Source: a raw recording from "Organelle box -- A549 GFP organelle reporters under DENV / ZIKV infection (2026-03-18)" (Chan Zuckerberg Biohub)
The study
Live A549 human lung adenocarcinoma cells, each well carrying one GFP-tagged organelle marker, were imaged in 3D on a spinning-disk confocal every 6 h, uninfected or with Dengue or Zika virus. This marker was filmed in one Zika well (D3, 8 fields), one Dengue well (C3, 8 fields) and one uninfected well (B3, 5 fields).

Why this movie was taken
It is one field of Zika well D3, part of a collection for comparing organelles across conditions; it was not chosen for what it shows. Left: GFP-tagged VPS35, a retromer/endosome marker, as a maximum projection that may not span the whole cell depth (gamma 0.7, fixed contrast; brightest parts can saturate). Right: label-free phase of the same field, one plane. There are four frames, at 0, 6, 12 and 18 h after the first; filming began a few hours after virus was added, dose not given. Scale 0.353 µm per pixel. No channel reports which cells are infected. Cells can move, divide or detach unseen between frames; bleaching, drift and focus are uncorrected. Fields of one well may overlap and are not independent replicates.

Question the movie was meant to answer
Do the VPS35 signal, its distribution, or the cells' shape and number change over 18 h in the Zika well, and how does this compare with the Dengue and uninfected wells?

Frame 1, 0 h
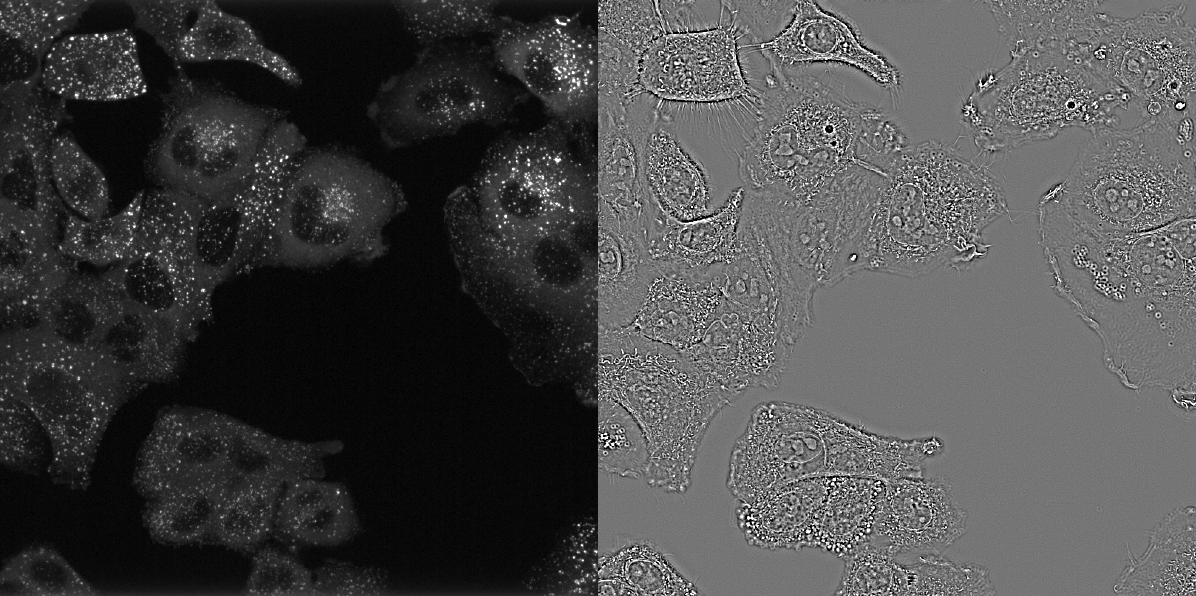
These A549 cells sort cargo through endosomes, and GFP-VPS35 marks where that sorting is set up. VPS35 is the scaffold of retromer, which cycles between the cytosol and endosome membranes, where RAB7 and SNX3 help recruit it. There it rescues receptors from lysosomal degradation and returns them to the Golgi or plasma membrane. Zika enters by endocytosis and fuses from acidified endosomes, then replicates on remodelled ER, so infection could affect this system directly or through general stress. The series asks whether the endosomes or the cells change over 18 h.

At this first time point retromer is on membranes in essentially every cell: discrete puncta stand out over a diffuse, probably cytosolic pool that is weaker in the nuclei. Spots overlying nuclei probably lie above or below them in the projection. Cells already differ: two neighbours gather fine puncta beside the nucleus, probably near the microtubule-organizing centre, while others scatter larger spots throughout the cytoplasm. Most cells are spread in islands with intact nuclei and ruffled free edges; one compact cell bristles with retraction fibres, and a few contain clustered vesicles. None of this identifies infection, and because virus was added hours earlier, this is not a pre-infection baseline.

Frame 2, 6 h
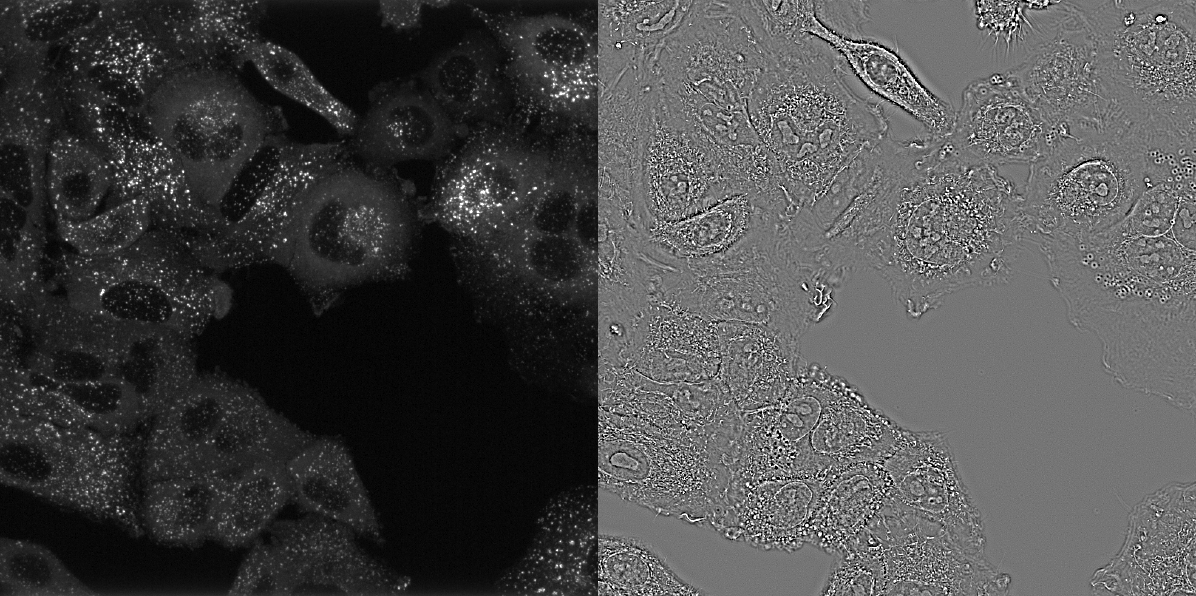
The cells are mainly spreading and migrating, while retromer stays on endosomes; they now cover about 73% of the field, up from 61%. The lower island now meets its upper-left neighbour, and cells bridge the upper gap, probably by lamellipodial crawling. The compact, bristling cell is no longer recognizable; flatter cells fill its area, so it may have respread or moved.

The two cells with fine juxtanuclear VPS35 puncta keep that arrangement, probably held by dynein-driven transport toward the microtubule-organizing centre, but both clusters are already about a fifth dimmer. Between them, a neighbour's nucleus has become long and narrow, probably squeezed as the cell stretches, yet its larger puncta persist.

The clearest redistribution is in what is probably the same cell in the right-hand island: puncta once spread around its nucleus, weighted toward its own island, now crowd on the side facing the gap it is approaching. Their centre of mass has crossed the nucleus by roughly 10 µm. Endosome transport toward the cell's front could do this, as could the nucleus moving rearward while the cell contracts and thickens. With no shared VPS35 change of similar size across the field, ordinary motility explains this interval as well as infection does.

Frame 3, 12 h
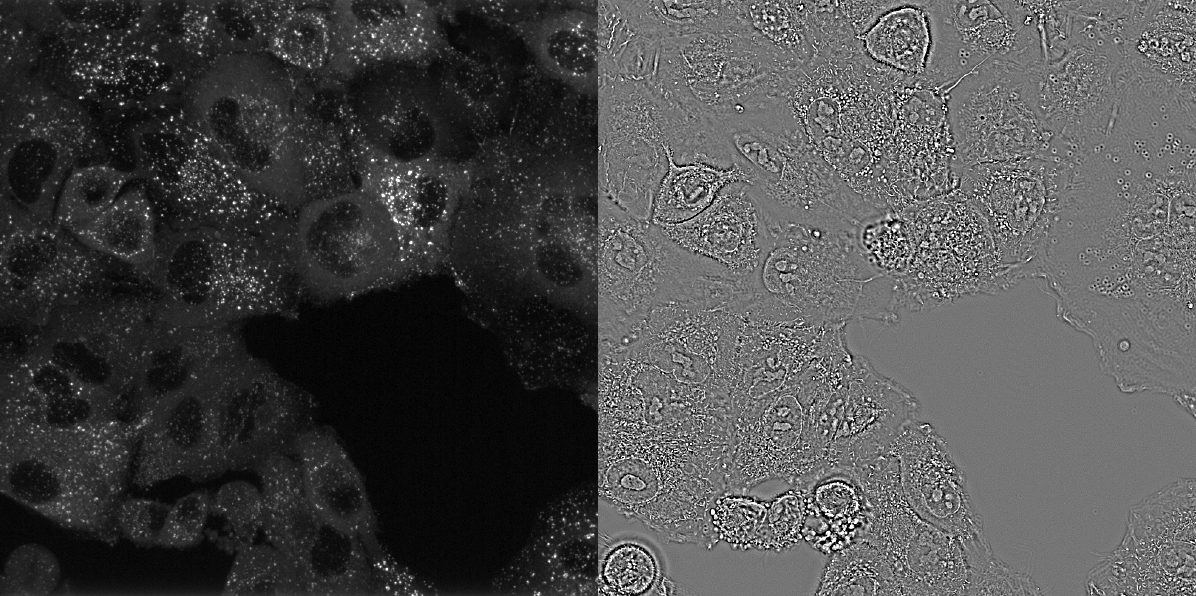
The cells keep migrating and closing ranks, while some at the lower margin round up. The bright, retromer-rich cell of the right-hand island has probably crawled about 24 µm to abut the central cell, narrowing the gap. Its nucleus is clearly visible again, but its puncta remain packed on the side facing the central cell, about 7 µm ahead of the nucleus, with others trailing toward its free edge. The placement has therefore outlasted the thickened shape seen at 6 h, which favours a front-facing endosome pool over crowding caused by cell shape alone.

The two cells with fine juxtanuclear VPS35 puncta keep that arrangement, though both clusters are dimmer again and the central cell's puncta have lost about half their initial contrast. Greater cell height or focus could explain this, as could retromer leaving those endosomes.

Along the lower gap, compact cells replace flat ones. One bears clustered blebs or vesicles, suggesting stress or early death. The adjacent pair, still rimmed with granules, matches two granule-rimmed neighbours that lay there before, so contraction is likelier than recent division. A granular, rounded body, probably a dying cell or its remains, also sits against the central cell, with no VPS35 signal of its own. The separate round cell shows mostly diffuse VPS35 without a clear nuclear void, consistent with mitosis or detachment. Most neighbours remain spread with abundant puncta, so retromer has not been lost across the field, and the rounding cannot be assigned to Zika.

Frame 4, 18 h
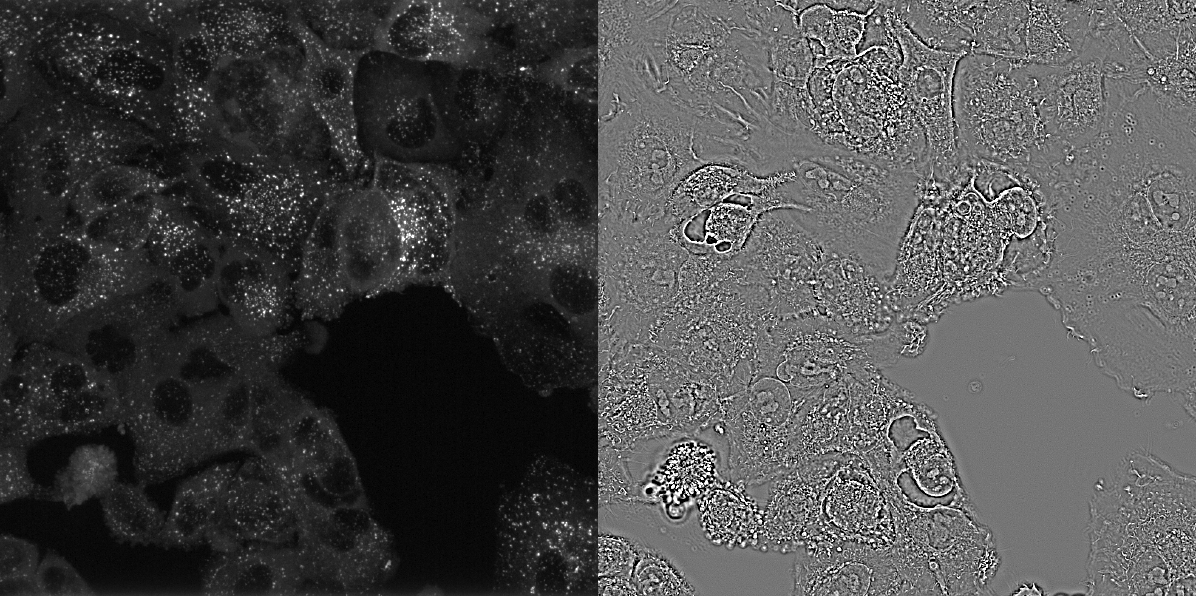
The cells keep crowding together, and a few become stressed or start dying, while retromer stays on endosomes in most of the others. The central cell and its retromer-rich neighbour now overlap in a thick, lobed mass. Large VPS35 puncta pack along their contact, the side where they already lay, so squeezing may only have tightened them. The two fine juxtanuclear clusters have faded further, to under half their first contrast; these cells may have thickened out of focus, but lost endosomal retromer is not excluded. In the large spread area at the right, by contrast, puncta now concentrate in a band between nuclei, probably by inward transport.

Where the separate round cell sat, two adjoining cells with dark nuclei now lie, supporting mitosis over detachment. Beside the lower gap, a blebbing cell holds mostly diffuse VPS35 with few distinct puncta, as expected of a dying cell.

Several cells now have large, smooth-edged clear spaces beside or around them, absent 6 h earlier. In the lower island these spaces largely exclude VPS35 and have no VPS35-rich rim, so they do not look like swollen retromer endosomes. They could be vacuoles, which Zika can induce in HeLa cells, fibroblasts and astrocytes [PMC9555206], or gaps or cell-in-cell contacts. With no infection marker, a Zika effect is unproven.

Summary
In these A549 cells, VPS35 marks endosomes where retromer retrieves receptors from the path to lysosomes; the diffuse signal is probably its cytosolic pool. At 0 h nearly every cell had VPS35 puncta, but their arrangement differed: two cells gathered fine puncta beside the nucleus, while many neighbours scattered larger ones. By 6 h the islands had spread and joined, and puncta in one right-hand cell had moved to the gap-facing side of its nucleus. By 12 h that cell had probably reached the central cell with its puncta still in front, so its endosome placement was not simply a passing change of shape. Compact cells appeared at the lower margin, including one with blebs or vesicles; a separate round cell was later replaced by two adjoining cells, consistent with division. By 18 h the central cells formed a thick, lobed mass with VPS35 puncta packed at their contact, the two fine juxtanuclear clusters had faded steadily, puncta gathered between nuclei at the right, and a blebbing cell held mostly diffuse VPS35. Most other cells kept their puncta, so retromer remained on endosomes while cells moved, crowded and occasionally deteriorated.

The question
This movie answers the question partly. VPS35 showed no field-wide collapse; redistribution was local and cell-specific (6, 12 and 18 h). Within cell-covered area, detected puncta fell slowly by about 12% (6.4 to 5.6 per 100 µm²), as did mean signal, with no abrupt step. Cell shape changed clearly: cells spread and merged at 6 h, some rounded at 12 h, and blebbing and clear spaces appeared at 18 h. Coverage rose from 61% to 83%, but migration across the field edges and possible division prevent a reliable claim about population growth.

Other fields give a first comparison. Puncta density also fell in a second Zika field (11%) and in two Dengue fields (22% and 28%), but did not fall in two uninfected fields (up 9% and 2%), where mean signal was nearly flat. This hints at a modest decline in both virus wells, stronger with Dengue. It is only one well per condition, fixed-threshold counting depends on brightness and cell thickness, and the uninfected fields lack the 6 h frame, so bleaching, focus or well effects remain possible. Coverage rose in every field, so spreading is not a virus effect. Large, smooth-edged clear spaces appeared at 18 h in both Zika fields, and none as conspicuous was seen in the Dengue or uninfected ones. Blebbing or dying cells also appeared in a Dengue field. Infection status is unknown throughout.

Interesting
1. The two cells with fine juxtanuclear VPS35 puncta have nuclei that are indented or paired around the cluster, recognizably from 0 to 12 h, and both clusters fade at every step, losing more than half their contrast by 18 h while the field loses far less. The arrangement could reflect a centrosome-centred endosome mass deforming the nucleus, or binucleate cells; the fading could be thickening out of focus or retromer release. Arrangement and fading are fairly certain, their causes are not. Stain pericentrin, lamin and endogenous VPS35 through the full depth, then depolymerize microtubules.

2. The large right-hand cell holds round phase vesicles that cluster near a nucleus at 0 h, are more dispersed by 12 h and look sparser at 18 h, without obvious matching VPS35 rings. Meanwhile VPS35 puncta nearby gather between nuclei, so the two populations seem to move oppositely. The vesicles could be lipid droplets, macropinosomes or swollen lysosomes. Dispersal is moderately certain; loss is not, given single-plane focus. Test with a neutral-lipid dye, dextran uptake and LAMP1.

3. At 18 h, a rounded cell near the lower island's free edge seems partly ringed by a crescent-shaped clear space that largely excludes VPS35; similar spaces appear elsewhere in this field and in a second Zika field at the same time. Cell-in-cell invasion (entosis) is possible, but vacuoles pushing a cell's own nucleus aside, or fluid trapped between crowded cells, would look similar; confidence in the cause is low. Test with membrane dye in 3D, faster imaging, ROCK inhibition and viral-antigen staining, in replicate wells.

